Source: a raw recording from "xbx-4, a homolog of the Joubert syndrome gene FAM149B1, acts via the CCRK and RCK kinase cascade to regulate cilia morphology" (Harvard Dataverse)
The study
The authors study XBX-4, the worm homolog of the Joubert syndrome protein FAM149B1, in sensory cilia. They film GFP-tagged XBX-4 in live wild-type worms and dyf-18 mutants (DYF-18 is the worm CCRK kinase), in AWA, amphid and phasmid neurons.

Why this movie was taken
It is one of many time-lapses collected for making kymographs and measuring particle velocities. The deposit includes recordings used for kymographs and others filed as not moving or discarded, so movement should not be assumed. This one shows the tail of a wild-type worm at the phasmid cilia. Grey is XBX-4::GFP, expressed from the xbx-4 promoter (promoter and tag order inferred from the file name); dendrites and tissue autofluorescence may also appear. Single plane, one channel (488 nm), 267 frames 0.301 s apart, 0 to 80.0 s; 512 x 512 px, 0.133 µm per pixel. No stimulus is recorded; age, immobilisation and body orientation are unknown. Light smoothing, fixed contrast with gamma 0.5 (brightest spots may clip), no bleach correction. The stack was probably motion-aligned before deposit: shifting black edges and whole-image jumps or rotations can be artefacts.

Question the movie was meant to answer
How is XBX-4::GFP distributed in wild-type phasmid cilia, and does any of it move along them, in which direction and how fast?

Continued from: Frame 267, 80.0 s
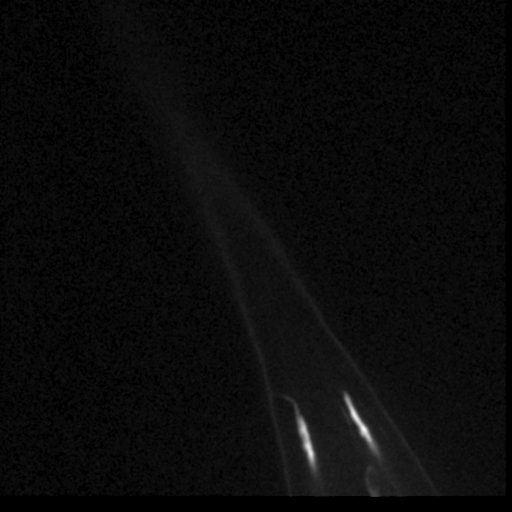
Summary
The phasmid neurons PHA and PHB extend cilia toward a cuticular pore. In other work, kinesin-II and OSM-3 carry cargo outward along these axonemes and dynein returns it. In this wild-type worm, XBX-4::GFP is concentrated in both ciliary bundles from 0 s, while the probable dendrites are faint. One bundle carries a swelling about 5 µm from its visible distal end. The other is brighter in its bodyward half and tapers into a thin, curved, probable distal segment.

A standing pool and moving XBX-4 coexist. The swelling and the paired peaks keep their places for 80 s. Between the swelling and the distal end, weak bands, about 5% brighter than their surroundings, move outward, most clearly at 13–22, 21–29, 31–36, 57–62 and 69–75 s.

The tail slipped and tilted at 25.3 s, brightening the bodyward ends and dimming the distal parts at once. It then gradually slid back. By 80 s the swelling is about a quarter dimmer and the curved bundle's halves are more even, probably through tilt and some bleaching. The thin segment near the cuticle flickers over about a second while the cuticle stays steady. Focus or weak exchange could cause this.

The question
Yes, some XBX-4 moves along the cilium. In the swollen bundle it moves outward at about 0.55 µm/s on average, from about 0.35 µm/s near the swelling to about 0.75 µm/s near the visible end. For comparison, other work gives about 0.5 µm/s for kinesin-II alone and 0.75–0.8 µm/s for both kinesins together [PMC3112216]. A companion wild-type recording with a similar view, possibly of the same animal, shows the same direction at about 0.7 µm/s. The swelling stays still while the bands move, so tissue drift cannot explain them.

I found no reliable inward movement, but weak or fast retrograde bands would have been missed. In the curved bundle no direction could be established. Bands of similar contrast would probably have shown in its middle part, but not in its dim distal segment.

The distribution is fairly clear: XBX-4 is abundant along the main bundles and sparse in the one visible probable distal segment. Without markers, the ciliary base, middle segment and individual PHA and PHB cilia cannot be assigned.

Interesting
1. The bands speed up as they travel. In other work IFT trains do this as they leave the base and OSM-3 takes over from kinesin-II [PMC7018031, PMC11043347]. I am confident of the outward direction and fairly confident of the acceleration, but the motor is inferred. Co-imaging an IFT protein, and filming XBX-4 in *klp-11* or *osm-3* mutants, would test it.

2. XBX-4 has persistent local maxima: the swelling, and paired peaks about 1 µm apart in the other bundle. The curved bundle and its extension together span about 12 µm, longer than the 7–8 µm of one phasmid cilium [PMC9300729, PMC11043347], so staggered cilia or dendritic endings are probably included. The maxima could be ciliary bases, where IFT proteins are known to pool. Transition-zone markers and single-neuron labelling would locate them, and FRAP would test exchange.

3. XBX-4 falls sharply where the thin segment begins. Other Joubert proteins, such as CEPH-41 and ARL-13, are also confined to or enriched in the proximal cilium [PMC8185565], but a thinner, tilted cilium would look similar. Comparing XBX-4 with a uniform ciliary marker, in wild type and *dyf-18*, would separate these.

